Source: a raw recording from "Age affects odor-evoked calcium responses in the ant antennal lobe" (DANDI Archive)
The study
The authors image the antennal lobe of living clonal raider ants (Ooceraea biroi) of two ages, about two weeks (nurse-like) and two months (forager-like), to ask whether odour coding differs. Ants receive general odorants, alarm pheromones or paraffin oil solvent.

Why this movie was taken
It is one of many trials collected across ants, ages and odours, not chosen for what it shows. A 20-day-old line B worker receives 48% propionic acid, a general odorant, triggered from 2.4 to 7.4 s. GCaMP6s, in Orco-positive olfactory sensory neurons (ObirOrco-QF2, 15xQUAS-GCaMP6s), reports calcium in their axons in the glomeruli. Right lobe; up is lateral, right anterior, though the picture may be rotated or mirrored. Top row: mean of 4 planes 25-70 µm deep; bottom: 4 planes 85-130 µm deep. Left: fluorescence, contrast set separately per row. Right: change from the mean of the first 3 volumes (dark grey none, brighter a rise, black a fall). Two-photon, 40 volumes 1.21 s apart, 0-47.18 s; 0.385 µm per pixel. Only 8 of 33 planes are used, so some glomeruli are missed. Planes are aligned in x and y only; depth shifts can cause flicker or bright and dark mottling, and bleaching slow dimming.

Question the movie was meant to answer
Does glomerular calcium change around the odour stimulus in this young ant, and if so where and when?

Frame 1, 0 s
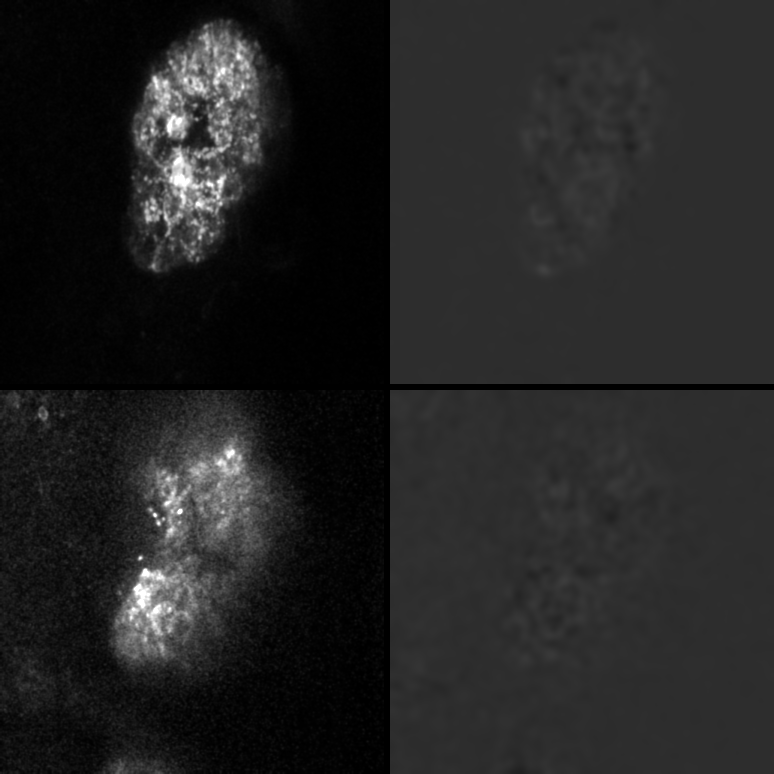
The ant's antennal lobe is at rest, before the odour pulse. Orco-positive olfactory sensory neurons send their axons from the antenna into this lobe. In insects generally, each such neuron expresses one tuned odorant receptor with Orco, and neurons sharing a receptor usually converge on one glomerulus, where they excite projection neurons and local interneurons. Odour binding opens the receptor channel, spikes reach the terminals and calcium enters, so GCaMP6s reports the input to each glomerulus. In earlier work on this species, single odorants activated only a few of about 500 glomeruli.

Resting GCaMP6s fills the axon terminals: the superficial planes show a densely packed, granular neuropil with an unlabelled pocket, probably a core or tract without Orco axons, and the deeper planes show two labelled masses separated by a dim cleft. Brightness here reflects reporter amount and axon density as well as calcium, so bright spots are not necessarily active.

The change maps are nearly flat, with faint mottling and a weak bright spot at one end of the superficial lobe. This volume belongs to the baseline, so that is most likely noise or slight movement. Propionic acid will test which inputs respond; many insects detect acids largely through Orco-independent ionotropic receptors, so a sparse response would not be surprising.

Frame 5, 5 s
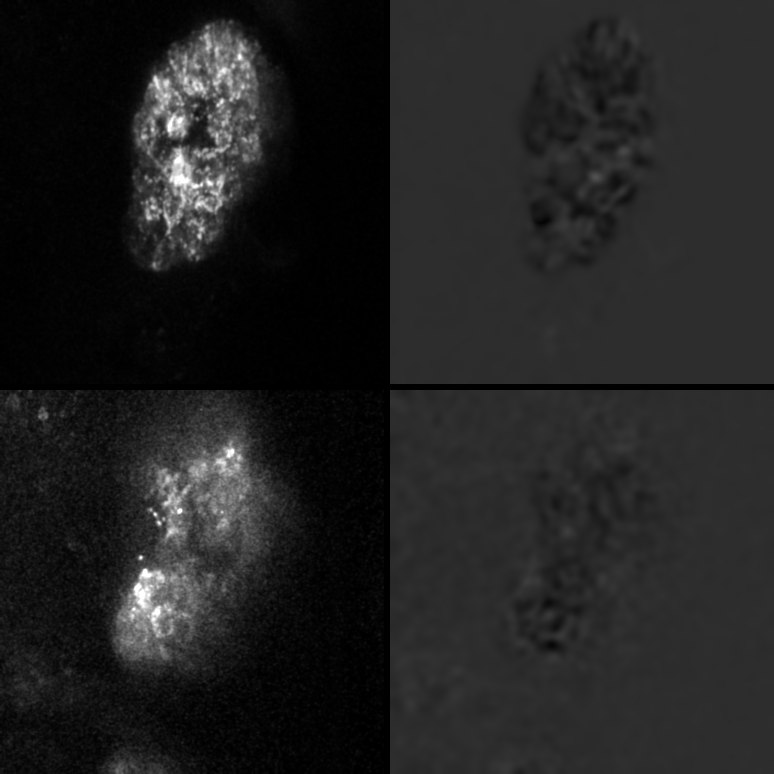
Propionic acid has now been on for about 2.5 s, yet no glomerulus shows a clear calcium rise. From the first volume after odour onset, the superficial lobe instead turns into a fine mosaic of falls with a few small rises, and the deeper mass shows a weaker version, mostly falls. The pattern largely persists into the next volume, while the axon terminals look almost unchanged in raw fluorescence.

Rises and falls packed side by side across many glomeruli suggest slight tissue movement in depth, perhaps because the ant reacted to the odour or airflow. Two small rises near the far edge and middle of the superficial lobe last both volumes and could be weak receptor input, but they barely exceed the mottling. The broader falls could also reflect presynaptic inhibition by local interneurons, known in other insects; this is a guess. The weak end spot noted at rest reversed in the next volume, supporting flicker.

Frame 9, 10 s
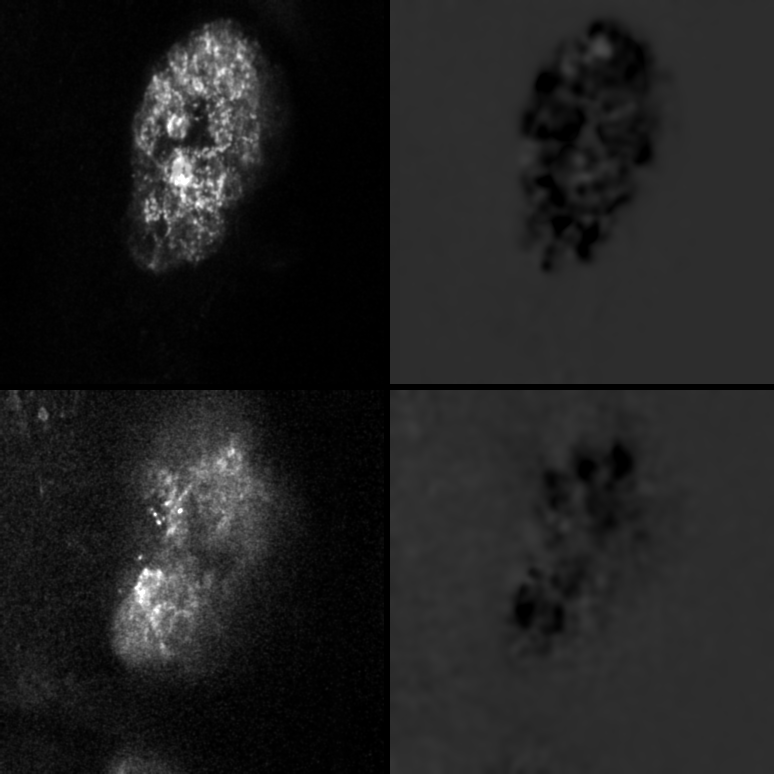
The Orco-positive axons of one glomerulus now probably take up calcium in response to propionic acid. It is a dim glomerulus on the flank of the superficial lobe, beside and slightly below the level of the unlabelled core. Its terminals first exceed rest at 7 s, are about 20% brighter at 8 s and about 25% brighter at 10 s, while neighbouring glomeruli darken. The rise begins some 5 s after the trigger, so odour delivery is probably slow or input builds gradually. It is faint, but in a second propionic acid trial from this ant the matching spot rises on the same schedule and several times more strongly, which makes chance mottling unlikely.

A brighter-looking cluster below the core, at 5, 7 and 8 s, is a poorer candidate. It fades at 6 s, and it roughly follows a faint arc outside the lobe that comes and goes in the same volumes. The two share a cause, probably small depth movement.

About 2 s after the pulse, falls deepen across both depths, and mean lobe fluorescence drops by about 6% in one volume. The axon terminals keep nearly the same outlines, so the shift in depth is slight; bleaching or presynaptic inhibition may add to the falls.

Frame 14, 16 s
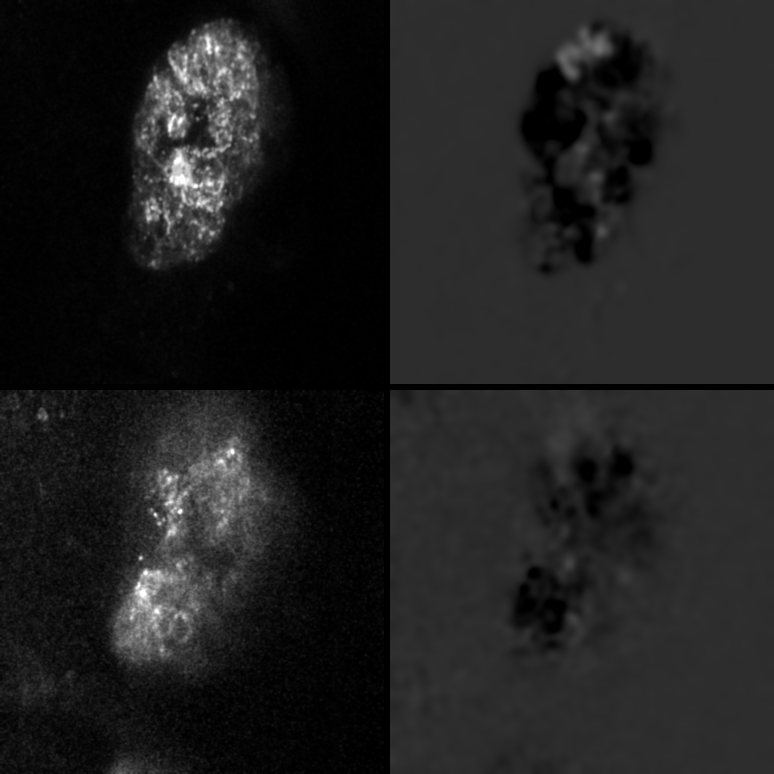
The flank glomerulus's calcium signal peaks and then subsides. Its axon terminals are about 30% brighter than at rest by 11 s, stay about 20% brighter through 13 s and are back at the resting level by 16 s, roughly 8 s after propionic acid ended. Such a slow rise and fall suits GCaMP6s following odour input that outlasts the pulse. The surrounding tissue does not recover, so the return is not simply the lobe moving back. This remains the only likely odour response so far.

Elsewhere the tissue is still drifting. Falls spread and deepen through the superficial glomeruli, most strongly on the flank beside the unlabelled core, while deeper falls fluctuate but persist. One patch at the end of the superficial lobe does the opposite: its rise is evident by 11 s, grows and holds through 16 s. A delayed response is possible there, but the axon terminals also change outline, with a dark cleft sharpening between streaky bundles, and a ring-like outline becomes clearer in the deeper mass. Different glomeruli are therefore probably drifting slowly through the imaged depths. Bleaching may add to the falls, but it would not redraw the terminals.

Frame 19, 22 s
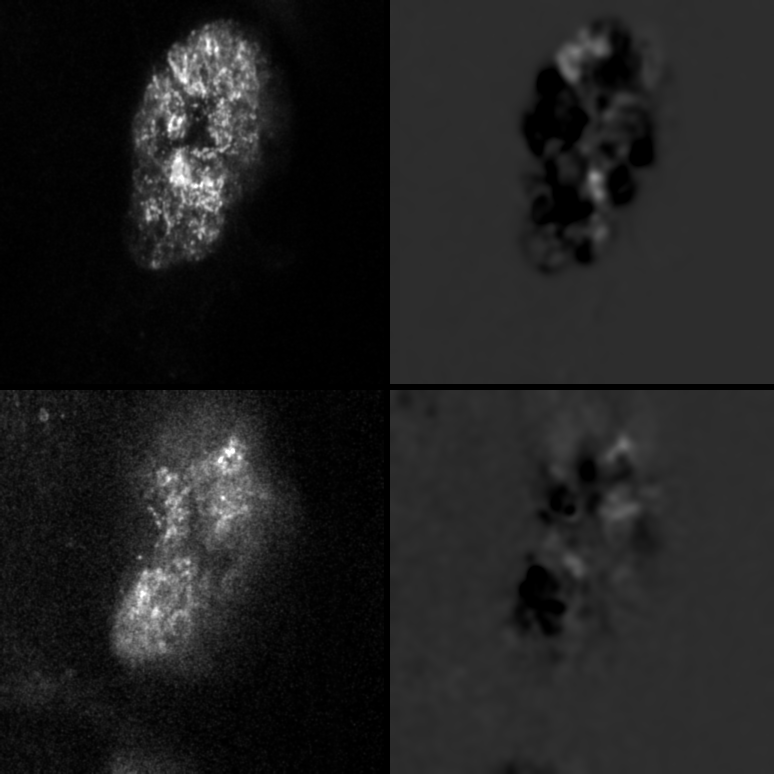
The antennal lobe stays in a displaced position, with smaller fluctuations in its deeper part. Nearly 15 s after propionic acid ended, the superficial falls beside the unlabelled core persist, and the rise at one end has held since 11 s without clear decay. GCaMP6s usually decays within a few seconds once calcium drops, as the flank glomerulus did by 16 s, so this plateau with still-altered axon outlines fits displaced tissue better than a delayed receptor response. A small rise near the middle of the superficial lobe strengthens at 21-22 s, too late to link readily to the odour.

In the deeper planes, falls merge in one mass, although its ring-like outline remains visible. The other mass brightens weakly at 18 s, fades, then brightens more at 22 s. Several separate spots there rise in the same volumes, which suggests intermittent depth movement, perhaps from muscle or haemolymph pumping. Spontaneous axon activity could also contribute, because outlines in the first mass change little.

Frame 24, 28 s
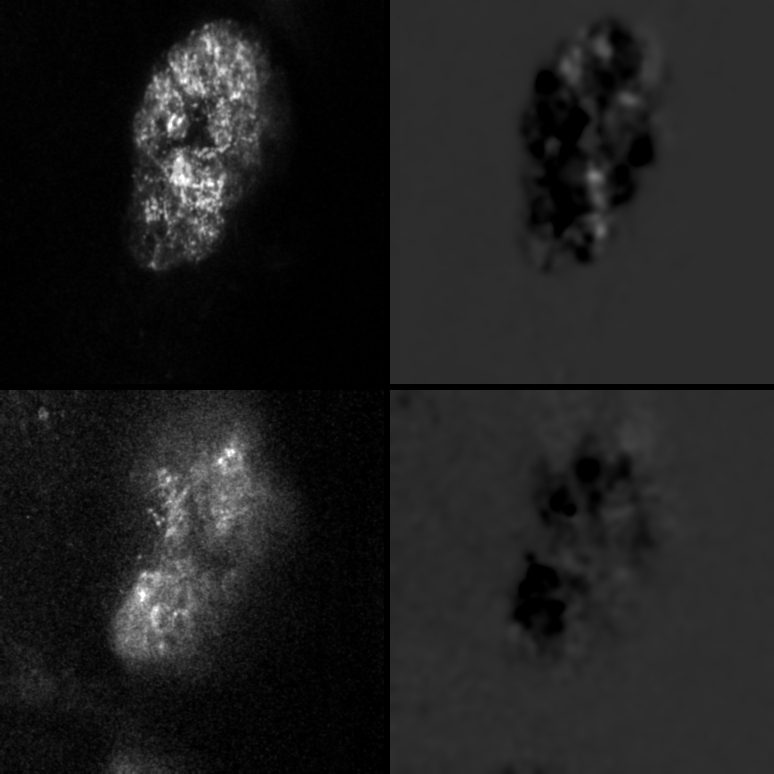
The antennal lobe is still drifting slowly about 20 s after propionic acid ended, and no new odour-linked response emerges. The rise at one end of the superficial lobe fades gradually rather than abruptly: from about 40% above rest at 22 s it declines to under 20% at 28 s. The streaky axon bundle there dims over the same period, while the dark cleft beside it remains recognisable. A fade this slow would be unusual for GCaMP6s after a single burst and fits terminals drifting slowly out of the imaged planes, though a slow fall in calcium cannot be excluded. Falls beside and below the unlabelled core merge further, while the small mid-lobe rise persists.

In the deeper second mass, the rises fade over about 3 s, and only the end spot flickers back at 27 s. That decay would suit GCaMP6s after a brief spontaneous burst, but depth movement could produce it too. The first mass stays low throughout; bleaching may contribute.

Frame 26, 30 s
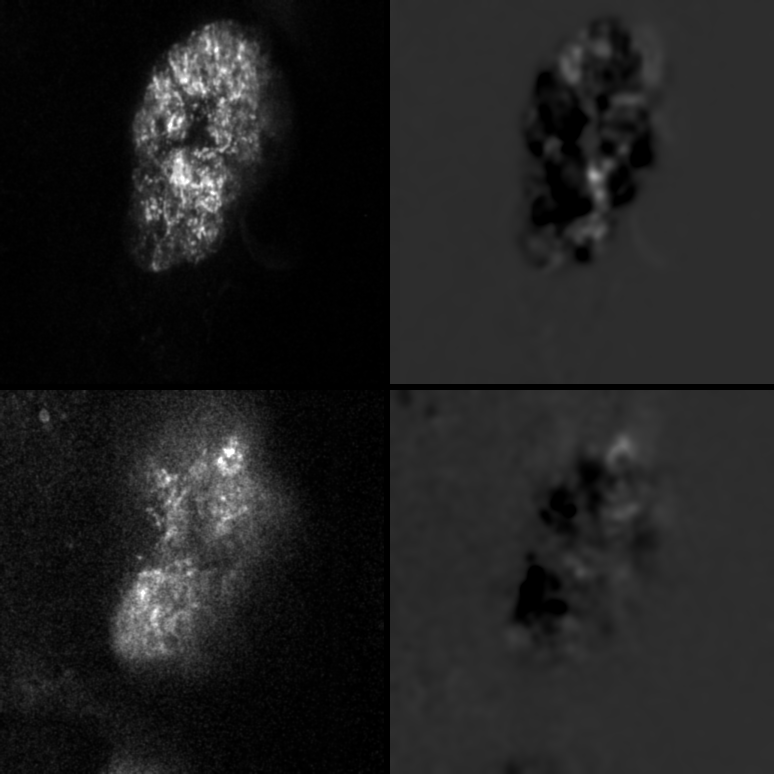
The antennal lobe keeps moving slightly in depth more than 20 s after propionic acid ended. A thin, faint arc outside the superficial lobe is visible again at 29 and 30 s, as it was at 4 and 7-8 s. It lies beyond the glomerular neuropil, so it is probably a tracheal wall or sheath carried in and out of the imaged planes, not odour-driven axon terminals. Its return is evidence for movement that does not depend on calcium.

The end of the deeper second mass brightens again, weakly at 29 s and clearly at 30 s, as its axon terminals change from a few spots to a ring-like cluster. Similar rises there at 18, 22 and 27 s suggest that the same tissue passes repeatedly through these planes, perhaps with pumping or muscle contractions. Spontaneous bursts in one glomerulus could also recur, but the changing outline favours movement.

The superficial end rise stays weak, and the small mid-lobe rise persists. Falls remain strong beside the unlabelled core and in the deeper first mass.

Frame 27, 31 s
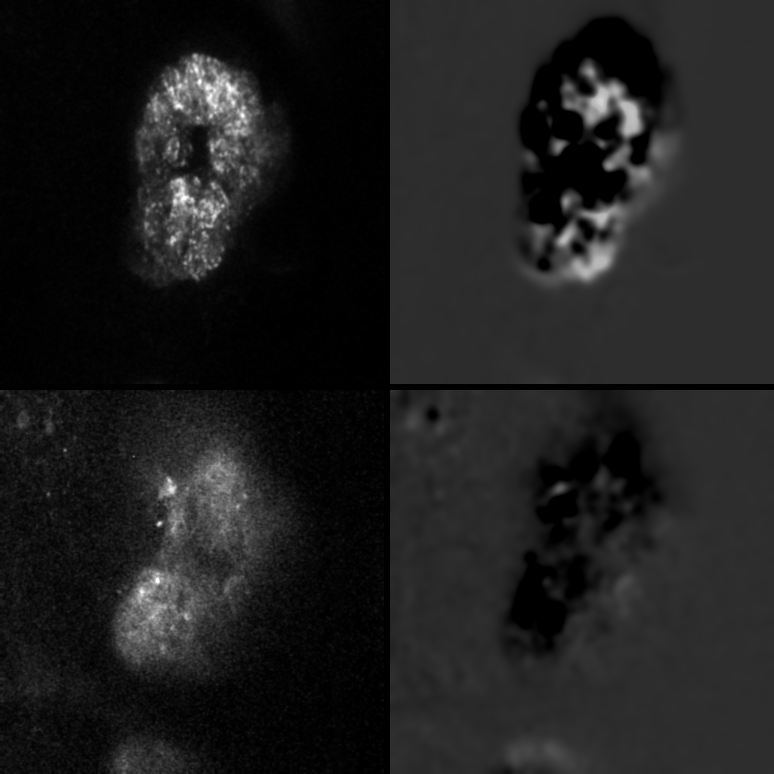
The antennal lobe makes its largest jump yet within one volume, about 24 s after propionic acid ended. The superficial neuropil draws back from one end and extends slightly at the other, while the unlabelled core opens into a larger, sharp-edged gap. Axon terminals have therefore left the end that now reads as a broad fall, and the new rises on the inner side of that end, along one flank and at the opposite end probably mark brighter glomeruli moved into those places.

The deeper planes shift at the same time. The ring-like cluster at the end of the second mass vanishes, leaving smoother neuropil, and a separate labelled structure becomes clearer well beyond the lobe. The faint arc outside the superficial lobe is also lost. Calcium cannot reshape tissue like this, so the brain probably moved abruptly in depth, perhaps with tilt, from a muscle contraction or struggle. Real glomerular activity cannot be read from this volume.

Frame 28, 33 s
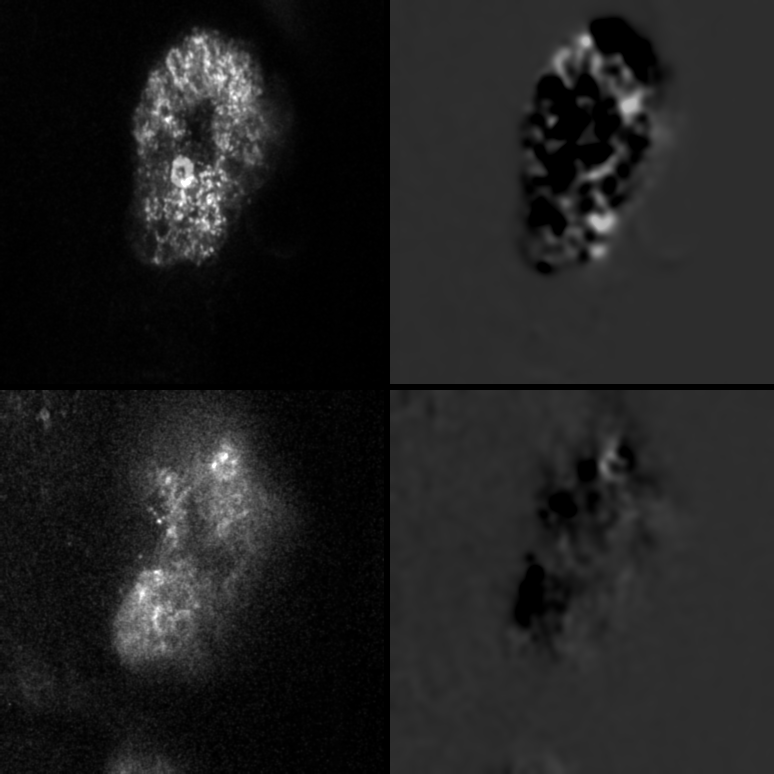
The antennal lobe springs most of the way back within one volume, so the jump at 31 s was a brief, largely reversible displacement. The superficial neuropil refills much of the end it had left and withdraws from the opposite end, where the broad rise shrinks to small spots. In the deeper planes, the bright terminal cluster at the end of the second mass returns and the labelled structure beyond the lobe dims. The faint arc outside the superficial lobe is also back. Such recoil suits a brief muscle contraction or struggle, though its cause is not visible.

Recovery is incomplete: falls persist around the unlabelled core, at the outer end and in the deeper first mass. Below the core, axon terminals now form a crisp ring around a dark centre, probably one glomerulus cut through its middle; in some insects sensory axons fill mainly the glomerular rim. It shows no matching rise in the change map, so it is not evidence of activation. No odour response emerges.

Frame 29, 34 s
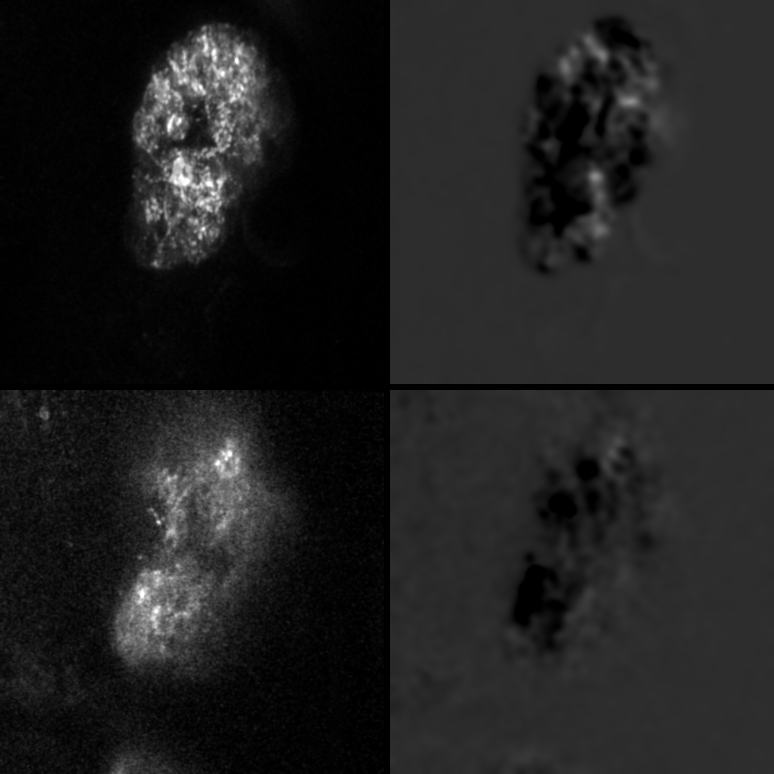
The antennal lobe continues to recoil toward its earlier position, and the superficial part moves more than the deeper part. Axon terminals refill more of the superficial end they had left, so the fall there shrinks and breaks up. The unlabelled core narrows as a bright terminal patch reappears beside it. The faint arc outside the lobe is also clearer.

Below the core, the crisp ring becomes a filled, irregular patch within one volume, still without a matching rise in the change map. This fits my earlier reading of one glomerulus cut through its middle: the section has probably moved toward its terminal-rich rim. The strong small rises of 33 s weaken together or give way to a faint streak along one flank, which again points to shifting tissue rather than calcium decay in particular glomeruli.

The deeper terminals barely change, apart from a weaker rise at the end of the second mass, and falls in the first mass persist. Nothing here suggests a late response to propionic acid.

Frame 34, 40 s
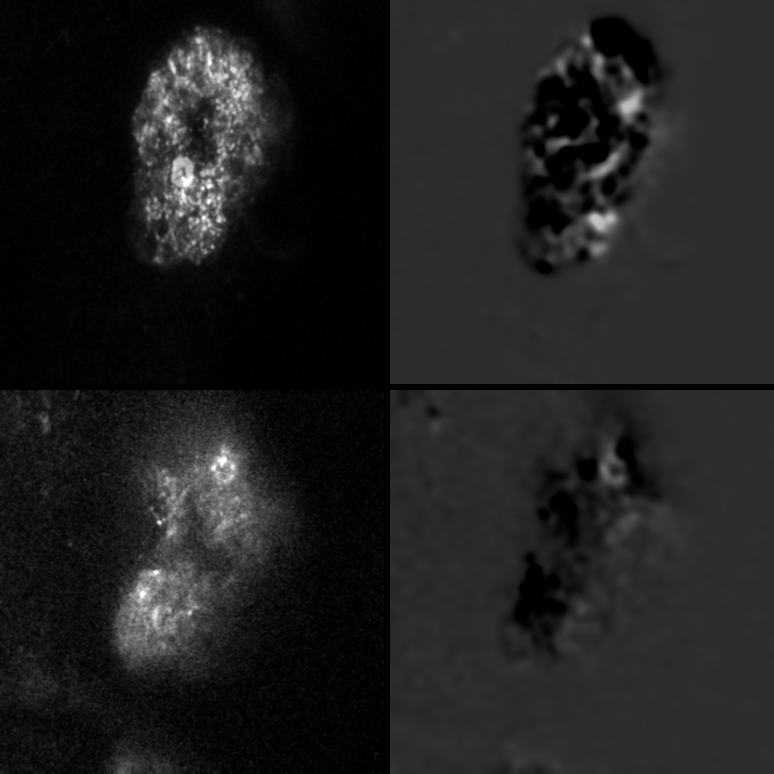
The antennal lobe rests for about 4 s, then moves again, and the deeper planes show it one volume before the superficial ones. From 34 to 39 s the superficial axon terminals keep nearly the same outlines and the fall at the outer end shrinks further, so the recoil was nearly complete. Falls that remain in this quiet phase probably reflect a lasting offset, perhaps with some bleaching.

At 39 s the deeper second mass dims and small round structures outside the lobe change position. At 40 s, more than 32 s after propionic acid ended, the superficial neuropil withdraws from its outer end, but by only about 1.5 µm, much less than at 31 s, and the bright terminal patch beside the unlabelled core disappears. The planes of a volume are scanned in turn, so one movement starting partway through a volume could reach the two depths in successive volumes.

Below the core, the crisp ring seen at 33 s returns in the same place, without a matching rise. The same glomerulus has probably been recut through its middle, so the lobe revisits a position it held during the earlier recoil. The deeper ring-like cluster and the new superficial rises accompany this rearrangement and are not evidence of a late odour response.

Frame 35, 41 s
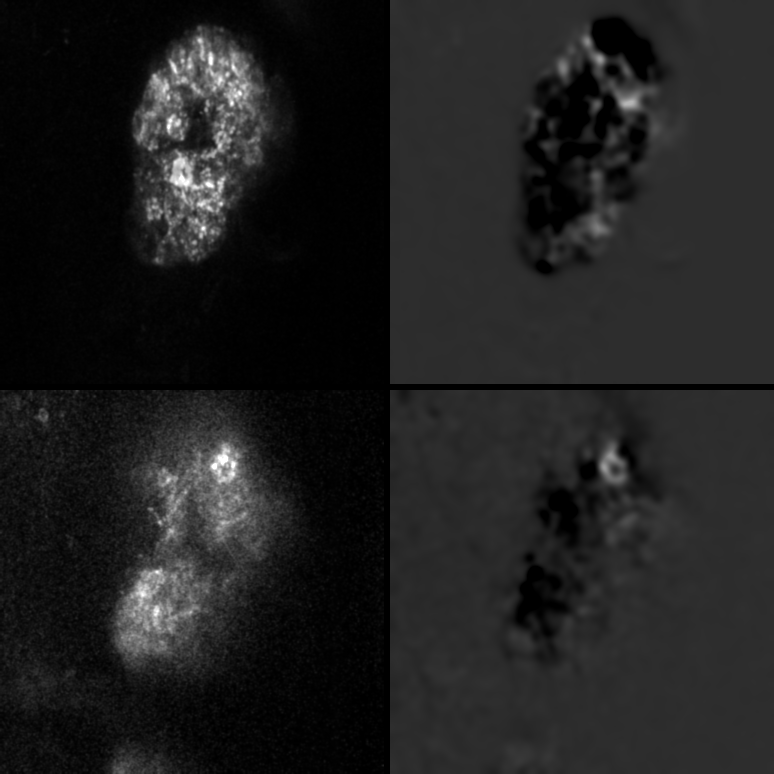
The antennal lobe recoils only in part after its second jump, and different regions move differently. Below the unlabelled core, the crisp ring of axon terminals fills in again within one volume and the bright patch beside the core returns, repeating the ring-to-patch sequence of 33-34 s. This supports one glomerulus being cut first through its middle and then nearer its rim. Unlike then, the superficial end stays withdrawn, with its broad fall unchanged, so the tissue is probably tilting or deforming rather than shifting as a block. The brightest superficial rises of 40 s weaken, and the streak along the flank is lost.

In the deeper second mass, the ring-like terminal cluster brightens while largely keeping its outline. Spontaneous calcium entry in one glomerulus is therefore possible, but nearby axon terminals rearrange too, so a change in depth remains more likely. Nearly 34 s after propionic acid ended, neither reading makes this an odour response.

